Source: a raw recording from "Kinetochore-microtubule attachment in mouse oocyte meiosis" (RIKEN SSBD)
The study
The authors ask how the stability of attachments between kinetochores and spindle microtubules is controlled in time and space during meiosis I, including the roles of Aurora B/C kinase, the phosphatase PP2A-B56 and the stretching of bivalents (paired homologous chromosomes).

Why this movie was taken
The collection follows PP2A-B56ε in live oocytes with or without monastrol, an inhibitor of the spindle motor kinesin-5 (Eg5). The file name includes 'monastrol', but that is the name of a mixed set; whether this oocyte was treated is not recorded, nor is any time of addition. Left panel: confocal fluorescence, maximum projection of 25 planes 1 µm apart, so depth is lost. Green is 3mEGFP-PP2A-B56ε (by the folder name); magenta is not named and marks chromosomes or kinetochores. Right panel: transmitted light, middle plane only. Each panel is about 30 µm wide, 0.068 µm per pixel. There are 45 frames about 15.1 min apart, 0 to 662.7 min; the meiotic stage at time 0 is not recorded. Thirteen frames are missing and black. Whole-field jumps are probably microscope re-centring. Contrast is fixed for this movie, so a weak channel may be mostly background; bleaching is uncorrected.

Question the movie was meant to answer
Where is PP2A-B56ε relative to the magenta-marked structures, and does its signal there change over time, with or without monastrol?

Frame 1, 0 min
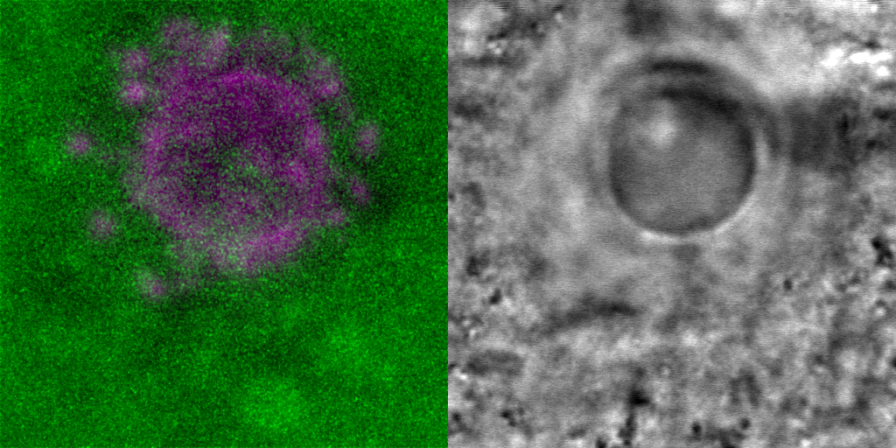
This is the nuclear region of a mouse oocyte at or near the start of meiosis I. Once the nucleus (germinal vesicle) breaks down, bivalents condense, microtubules assemble a spindle without centrosomes, and kinetochores capture microtubules over several hours. Aurora B/C phosphorylates kinetochore proteins and weakens attachments. PP2A-B56, recruited largely through BubR1 in other work, opposes it, so a correct attachment can stabilise as the bivalent is stretched. Kinesin-5 pushes spindle poles apart; monastrol would block this and reduce stretching, but this oocyte's treatment is unknown.

The oocyte still has a large, smooth, round nucleolus, about 10 µm across in transmitted light, inside a paler, less granular zone that is probably nucleoplasm. That puts it before nuclear breakdown or at its very beginning; the envelope itself is not clear enough to decide. Magenta-marked material forms a shell around the nucleolus, with fuzzy spots scattered outside it, consistent with chromatin gathered around the nucleolus and some chromosomes or centromeric regions lying farther out. No spindle-like arrangement has formed. PP2A-B56ε is diffuse through the surrounding cytoplasm, weaker over the nucleolus and its shell, and not clearly concentrated at the magenta spots, as expected if kinetochores have not yet recruited it.

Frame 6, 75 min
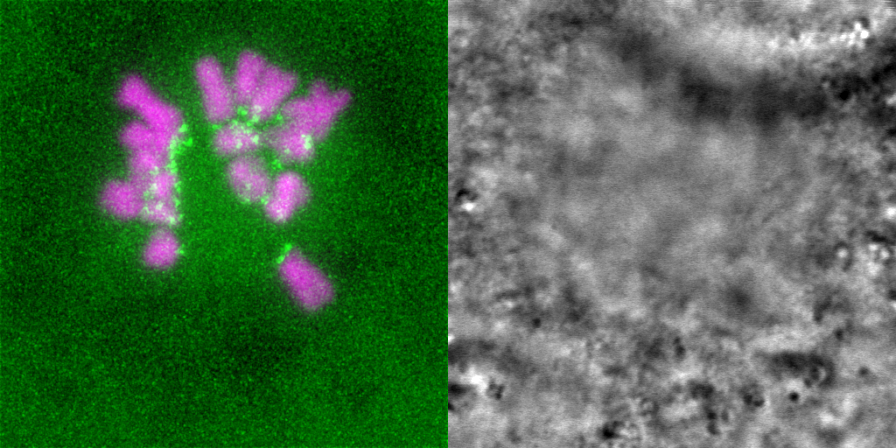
The oocyte has entered prometaphase I: its nucleolus has disassembled and its chromatin has condensed into separate bivalents. At 30 min the nucleolus still had its chromatin shell, but its outline was fading and the chromatin around it was clumping and extending outward. By 75 min the nucleolus is gone and compact rods surround a granule-poor zone. The missing frames hide when the envelope broke down. The magenta marker fills whole rods, so it labels chromatin rather than kinetochores.

PP2A-B56ε now forms bright foci on the bivalents, mostly at ends or sides facing the interior, while many arms point outward. These are probably centromeres or kinetochores, which lie near chromosome ends in mouse. Recruitment before alignment would suit a phosphatase positioned to counter Aurora B/C as attachments begin. Its diffuse signal is also clearly higher between the bivalents, roughly 1.7 times that in the cytoplasm farther out, perhaps because it enters the assembling spindle.

Microtubules are unlabelled. Inward-facing centromeres could reflect a normal early chromosome arrangement or a monastrol-induced monopolar spindle, so this frame cannot settle treatment.

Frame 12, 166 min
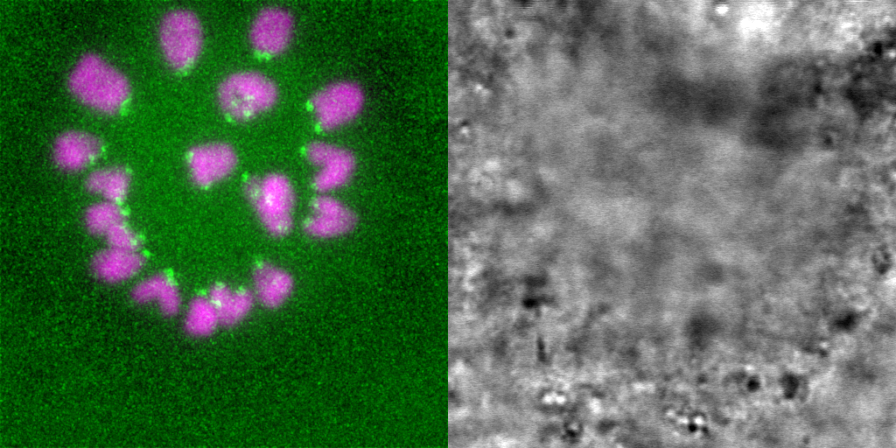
The bivalents have spread apart into a wide, hollow arrangement instead of gathering on a plate, and both homologs often seem to face the same side. The crowded clusters separated mostly by 105 min, then moved outward more slowly; the set now spans about 21 µm. Many bivalents have shortened from rods to ovals or notched hearts, consistent with continued condensation, with paired PP2A-B56ε foci on the inward side. Those over the middle probably lie above or below it, making a shell rather than an end-on ring.

The shell encloses the granule-poor zone, probably a ball of microtubules with kinetochores facing in and arms pushed out. Untreated mouse oocytes also begin with such an apolar sphere and elongate it only from about 2 h after nuclear breakdown [PMC12457643]. At most about 2.3 h have passed since the nucleolus was last seen, so the shell fits a normal early spindle as well as a monopolar one held by kinesin-5 inhibition.

PP2A-B56ε stays at the probable kinetochores, without clear loss, while bivalents show no obvious stretching between opposed centromeres. Its recruitment therefore seems not to require bipolar stretching, but attachment stability is not measured here. Its diffuse signal stays about 1.6 times higher inside the shell than outside, so it still accumulates in the probable spindle volume.

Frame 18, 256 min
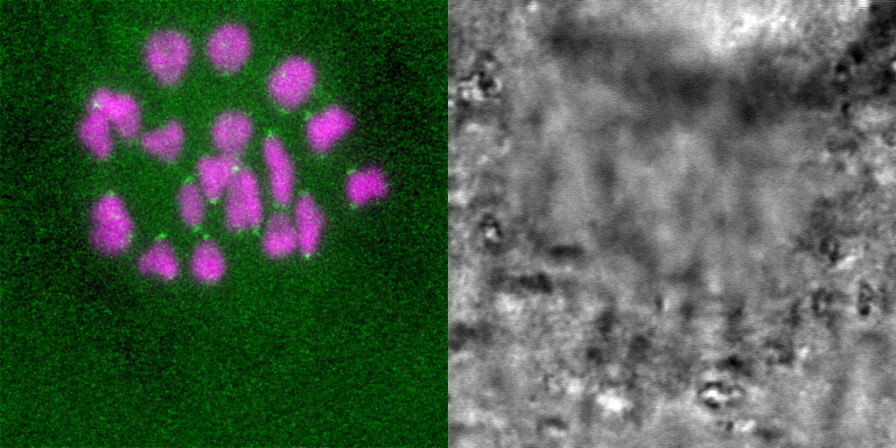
The oocyte is turning its hollow bivalent arrangement into a partly bipolar one. At 196 min one bivalent near the interior was already elongated, with PP2A-B56ε foci at opposite ends. By 241 min several such bivalents lay side by side along a shared axis, and they remain so at 256 min. Homologous kinetochores are probably being pulled toward opposite poles while cohesion resists. Missing frames hide most of the transition.

Biorientation is incomplete: many outer bivalents remain compact, some with foci still on their inward side, so probably lack opposing pulls. Inner bivalents also stretch before outer ones in normal oocytes [PMC12457643].

PP2A-B56ε foci have dimmed by about a third since 196 min on both stretched and compact bivalents, but the diffuse signal around them has fallen by about a quarter too. Most of the dimming therefore follows a general loss of signal, such as bleaching, and stretching brings neither obvious enrichment nor clear selective release.

This is about 3-4 h after the nucleolus disappeared, and other mouse oocytes take 3.4 ± 1.3 h from nuclear breakdown to a stable bipolar spindle [PMC7253481]. The timing is therefore not clearly late, and treatment remains unresolved.

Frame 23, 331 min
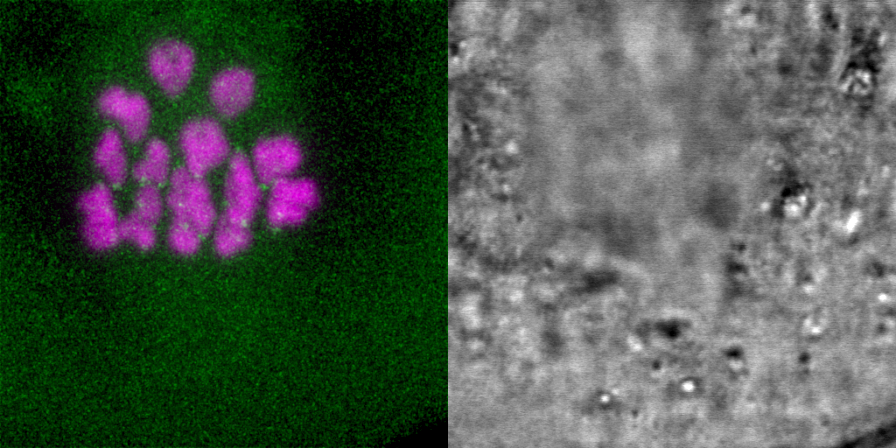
The bivalents are drawing together, but the oocyte has not formed a metaphase plate. Their spread narrows from about 20 to 16 µm, mostly after 271 min, as outer bivalents close in from the sides and crowd the central group. The earlier open shell becomes a wedge, with a dense row at one edge and several rounded bivalents still apart at the other. The granule-poor zone and the raised diffuse PP2A-B56ε around the bivalents have also narrowed into a column along the axis of the stretched ones, probably an elongating spindle whose far end holds the rounded bivalents.

Biorientation has not clearly spread. A few central bivalents remain elongated along the shared axis, while many others stay compact, and overlap makes some "long" shapes likely to be two bivalents end to end. Oocytes with too little kinesin-5 also stretch inner bivalents but not outer ones [PMC12457643]; here that is only a resemblance, and slow normal congression could look the same.

PP2A-B56ε foci still mark the ends of stretched bivalents at 271 min and become fainter by 331 min, though several remain. The diffuse signal falls in step, each being roughly half its 196 min level, so bleaching or optical depth could explain the dimming; selective release from kinetochores is not established.

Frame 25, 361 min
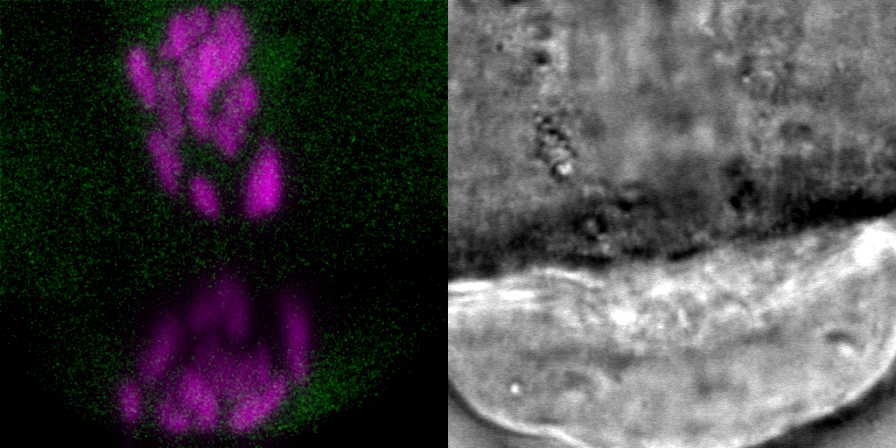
The oocyte has entered anaphase I: its homologous chromosomes have separated into two sets, about 18 µm apart centre to centre, and one lies in a rounded bulge at the cortex that is probably the forming first polar body. A dark boundary crosses between the sets, but whether cytokinesis is complete is unclear. The split itself falls between the frames. Separase probably cleaved arm cohesin, releasing homologs to spindle forces. Elongated chromosomes in both sets point toward the gap, consistent with arms trailing behind pulled kinetochores, and two chromosomes trail in the set kept by the oocyte, so segregation looks uneven.

Two-way separation shows that the spindle became functionally bipolar. Sustained, complete kinesin-5 inhibition is now unlikely, though partial or removed drug is not excluded.

PP2A-B56ε foci are no longer clearly visible. Kinetochore release at anaphase is plausible, but the diffuse signal is also weak, and bleaching or depth may contribute.

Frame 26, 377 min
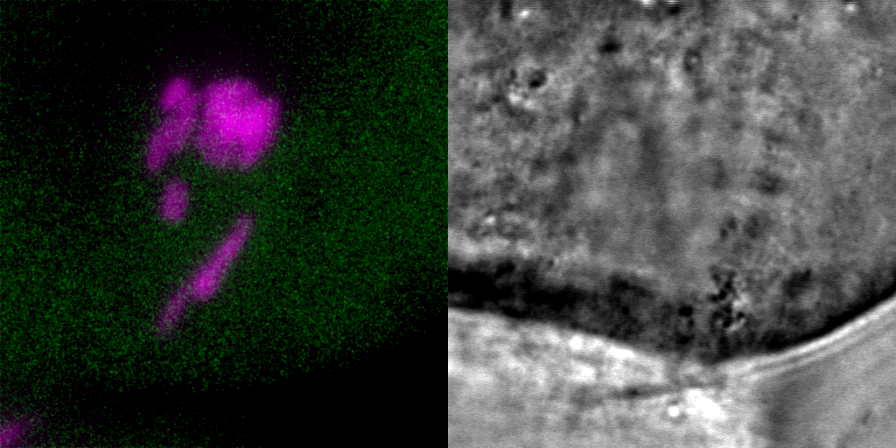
The oocyte is moving from anaphase I toward meiosis II, but segregation remains uneven. Most of the chromosomes it kept have collapsed from a loose set into a dense mass about 5 µm across, too tightly packed to count. Several remain outside it, including a strand about 10 µm long that reaches from near the mass toward the polar-body boundary. This strand could be a lagging chromosome stretched by microtubules from both poles, as in merotelic attachment elsewhere, or the two trailing chromosomes seen at 361 min now lying end to end. Its far tip nears the boundary, but the projection cannot show whether it crosses.

The polar body now meets the oocyte at a sharp notch, consistent with advancing cytokinesis, although closure is not resolved. The field has shifted, leaving only a fragment of the other chromosome set in view, so further separation cannot be measured.

PP2A-B56ε remains weak and diffuse, with no clear foci even on the isolated strand, so crowding does not explain their absence there. The diffuse signal near the chromosomes is down by only about 40% since 331 min, so the brightest foci should still have shown. This favours release from kinetochores, although depth and bleaching may contribute.

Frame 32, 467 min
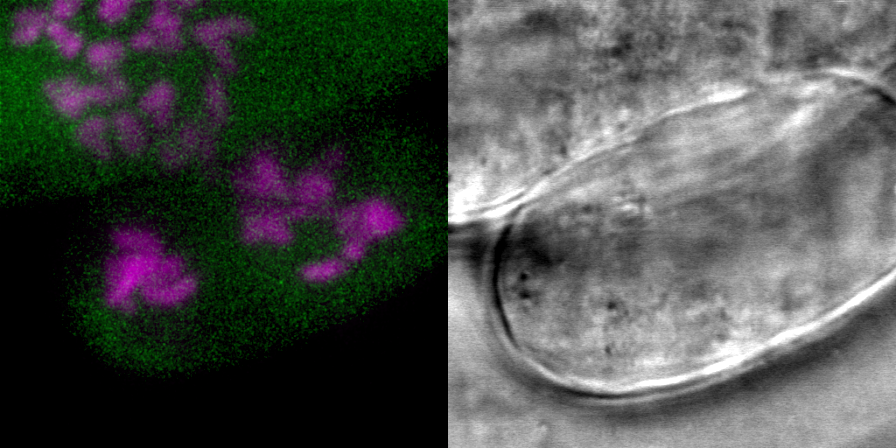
The oocyte has probably finished meiosis I and moved toward prometaphase II without visibly rebuilding a nucleus. Its chromosomes form a compact bar at 392 min and an arc at 407 min, loosen into a ring-like arrangement by 437 min, and are scattered at least 16 µm across by 467 min. Meiosis II spindle assembly is probably spreading them, though microtubules are unlabelled.

At 407 min a thin chromatin thread joins the retained set to a strand near the boundary, favouring a stretched laggard over two chromosomes end to end. Two elongated chromosomes still trail on the oocyte side at 437 min. The polar body, by 467 min a large smooth-edged lobe, holds a separate clump and a looser group, so its chromosomes disperse too. Cytokinesis looks complete, but a narrow bridge could be hidden.

Several PP2A-B56ε foci reappear on oocyte chromosomes at 437 min, and at least one on polar-body chromatin. They stand out although the diffuse signal is little stronger than during anaphase, so bleaching alone does not explain the earlier absence; release and re-recruitment as kinetochores prepare for meiosis II fit better. They are unclear again at 467 min, even though the oocyte's diffuse signal is brighter.

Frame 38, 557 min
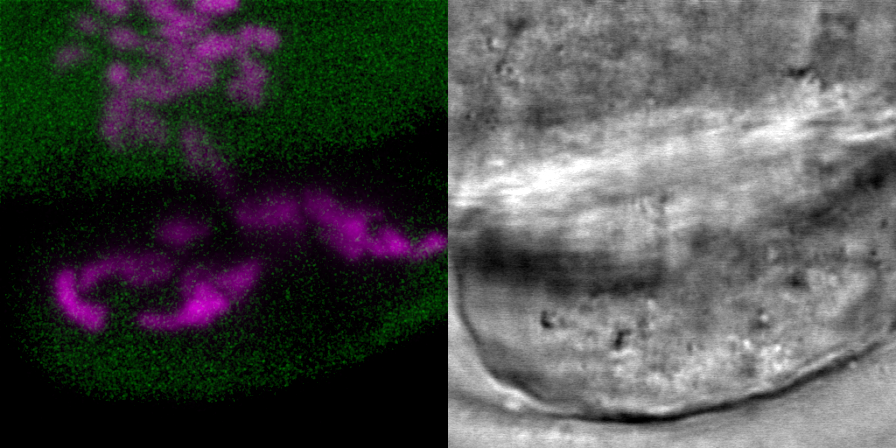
The oocyte is drawing its chromosomes closer together, but no metaphase II plate is visible. The separate bodies of 467 min crowd by 482-497 min into an irregular, overlapping cluster about 13 µm wide at 557 min. Microtubules are probably gathering them in a meiosis II spindle, although part of the set lies outside the field and missing frames hide the last hour. Faint, elongated chromatin stays near the polar-body boundary throughout, so at least one laggard has probably not joined the main group. Its tip approaches polar-body chromatin in projection, which keeps a hidden bridge possible.

The polar body's chromatin changes differently: its clump opens into a curved strand by 497 min, and its chromosomes then merge into long bands. These stay as bright as before, so aggregation or close packing fits, and decondensation is not shown.

A few weak PP2A-B56ε spots lie on or beside oocyte chromosomes at 482 min, the clearest at the edge of the cluster. They are nearly lost at 497 min and gone by 557 min, so recruitment after meiosis I is weak and does not last in the chromosomes still in view. Its diffuse signal remains stronger in the oocyte, while in the polar body it is mainly along the outer side.

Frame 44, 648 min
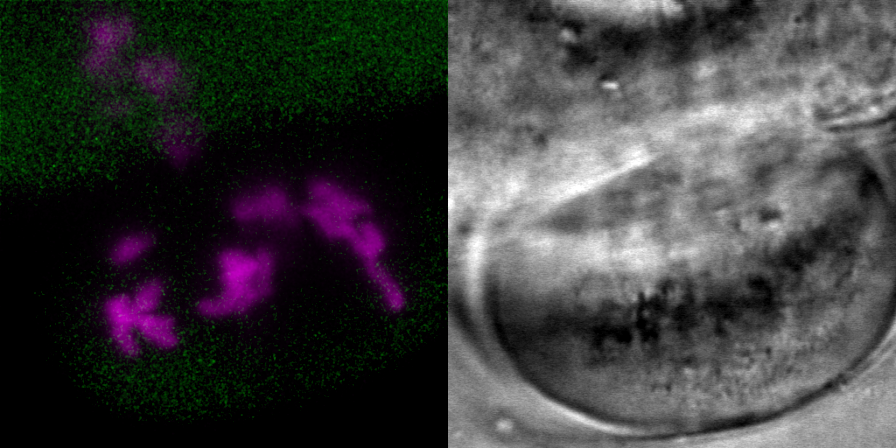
The oocyte gathers its chromosomes further but does not settle into a visible metaphase II plate. By 602 min its cluster is a narrower, soft-edged column with a faint tail toward the polar body, and the laggard is no longer distinct from it. The column bends by 618 min, and by 648 min only three faint patches in a line remain. The polar body's chromatin stays bright, so general bleaching is unlikely; the oocyte set has probably left the field or imaged depth.

The gap between the two chromatin sets widens from about 2.5 to 5 µm, most of it by 602 min, weakening the case for a chromatin bridge, although a fading tip would also make the gap look wider.

The polar body's bands resolve by 602 min into separate clumps, one with short arms, that barely move afterward. Its chromosomes therefore remain condensed, and it may lack a spindle able to align them. Its outline rounds.

PP2A-B56ε still forms no foci. Between 602 and 648 min its diffuse signal fades more in the polar body than in the oocyte, perhaps from loss of protein or rearranged cytoplasm.

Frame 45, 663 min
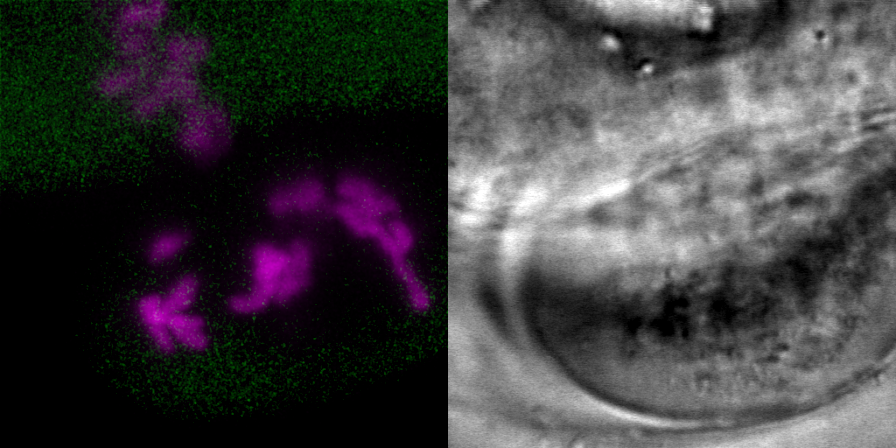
The oocyte ends the recording with its chromosomes still in an irregular, lobed column rather than a recognisable metaphase II plate. More of this set is visible than at 648 min: the three patches are now about five blurred, partly joined lobes spanning at least 12 µm and running out of the field. Their return supports a change in position or depth, rather than chromatin loss, as the reason they had faded. Alignment may be failing or slow, but a tilted or partly imaged spindle could look similar.

The polar body's clumps and short arms keep nearly the same arrangement as the whole cell shifts, so its chromosomes remain condensed without visible congression. The two sets stay clearly apart, with no connecting thread.

PP2A-B56ε remains diffuse and stronger in the oocyte, without foci. Across the movie, it marked probable kinetochores before stretching, then dimmed in step with its diffuse signal up to 331 min, so that decline need not be release. Its loss at anaphase and partial return at 437 min look more like real release and re-recruitment. Depth limits the later readings, and treatment remains unknown.

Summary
Condensed bivalents recruit PP2A-B56 to their kinetochores, where it can oppose Aurora B/C as a spindle assembled without centrosomes gradually pulls homologs toward opposite poles. At 0-30 min this oocyte still had its nucleolus and surrounding chromatin. By 75 min it was in prometaphase I, with separate bivalents carrying inward-facing PP2A-B56ε foci. The bivalents spread into a hollow shell by 166 min, as expected around an early apolar spindle or a monopolar one. From 196 to 256 min several stretched along a shared axis while outer ones stayed compact, so biorientation was partial; this timing is within the published range for mouse oocytes [PMC7253481]. They crowded together by 331 min without a visible plate, while the probable spindle narrowed into a column. By 361 min the homologs had separated into two sets, showing that the spindle had become functionally bipolar, but chromosomes trailed. The oocyte's set compacted at 377-392 min, scattered by 467 min, then regathered without a visible metaphase II plate by 663 min. The polar body's chromosomes stayed condensed and unaligned. No nucleus visibly reformed.

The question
The movie answers this partly. PP2A-B56ε was diffuse and weaker over chromatin at 0 min. By 75 min it formed foci on bivalents, probably at kinetochores because they later marked both ends of stretched bivalents. It was also enriched diffusely in the probable spindle volume. The foci stayed clear until about 196 min, then roughly halved by 331 min. The surrounding diffuse signal halved too, so this decline shows no selective release and no gain with stretching. None were visible at 361-407 min. Several returned at 437 min in the oocyte and one in the polar body, without much stronger diffuse signal, so release at anaphase and re-recruitment are likely. A few weak spots remained at 482-497 min. Two other recordings of this set (L4, L6) also lose foci around anaphase and regain some afterward; a third (L8) gains strong foci as bivalents stretch, so the prometaphase trend differs among oocytes. The monastrol comparison is not answered: treatment is unrecorded in all of them, and the shell and later bipolarity fit several histories.

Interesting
1. Anaphase followed incomplete biorientation, with inner bivalents stretched, outer ones compact and no plate at 331 min. Oocytes short of kinesin-5 show a similar inner-outer difference [PMC12457643], but they delay or block anaphase, which this oocyte did not obviously do. The checkpoint in oocytes tolerates rare misaligned bivalents [PMC3898714], although rapid alignment could hide between frames. Moderately sure. Image every 2-3 min with microtubule and Mad2 markers, and count chromosomes afterward.

2. A chromatin strand lagged at 377 min, joined to the retained set by a thread at 407 min. It could reflect merotelic attachment or unresolved cohesion or DNA linkage. The strand is clear, its cause uncertain. Label kinetochores and microtubules, fix at anaphase for cold-stable fibres, and test separase or topoisomerase II activity.

3. The presumed polar body is wide, nearly spanning the 30 µm field at 361 and 663 min. Two other recordings (L4, L6) form similarly wide lobes at first, so this may be common in the set rather than special to this oocyte. The spindle may divide the oocyte before migrating fully to the cortex, or flattening may exaggerate the width. Tentative, because the whole oocyte is never seen. Measure both cells' volumes at lower magnification, track spindle position, and compare untreated, monastrol-treated and washed-out oocytes.

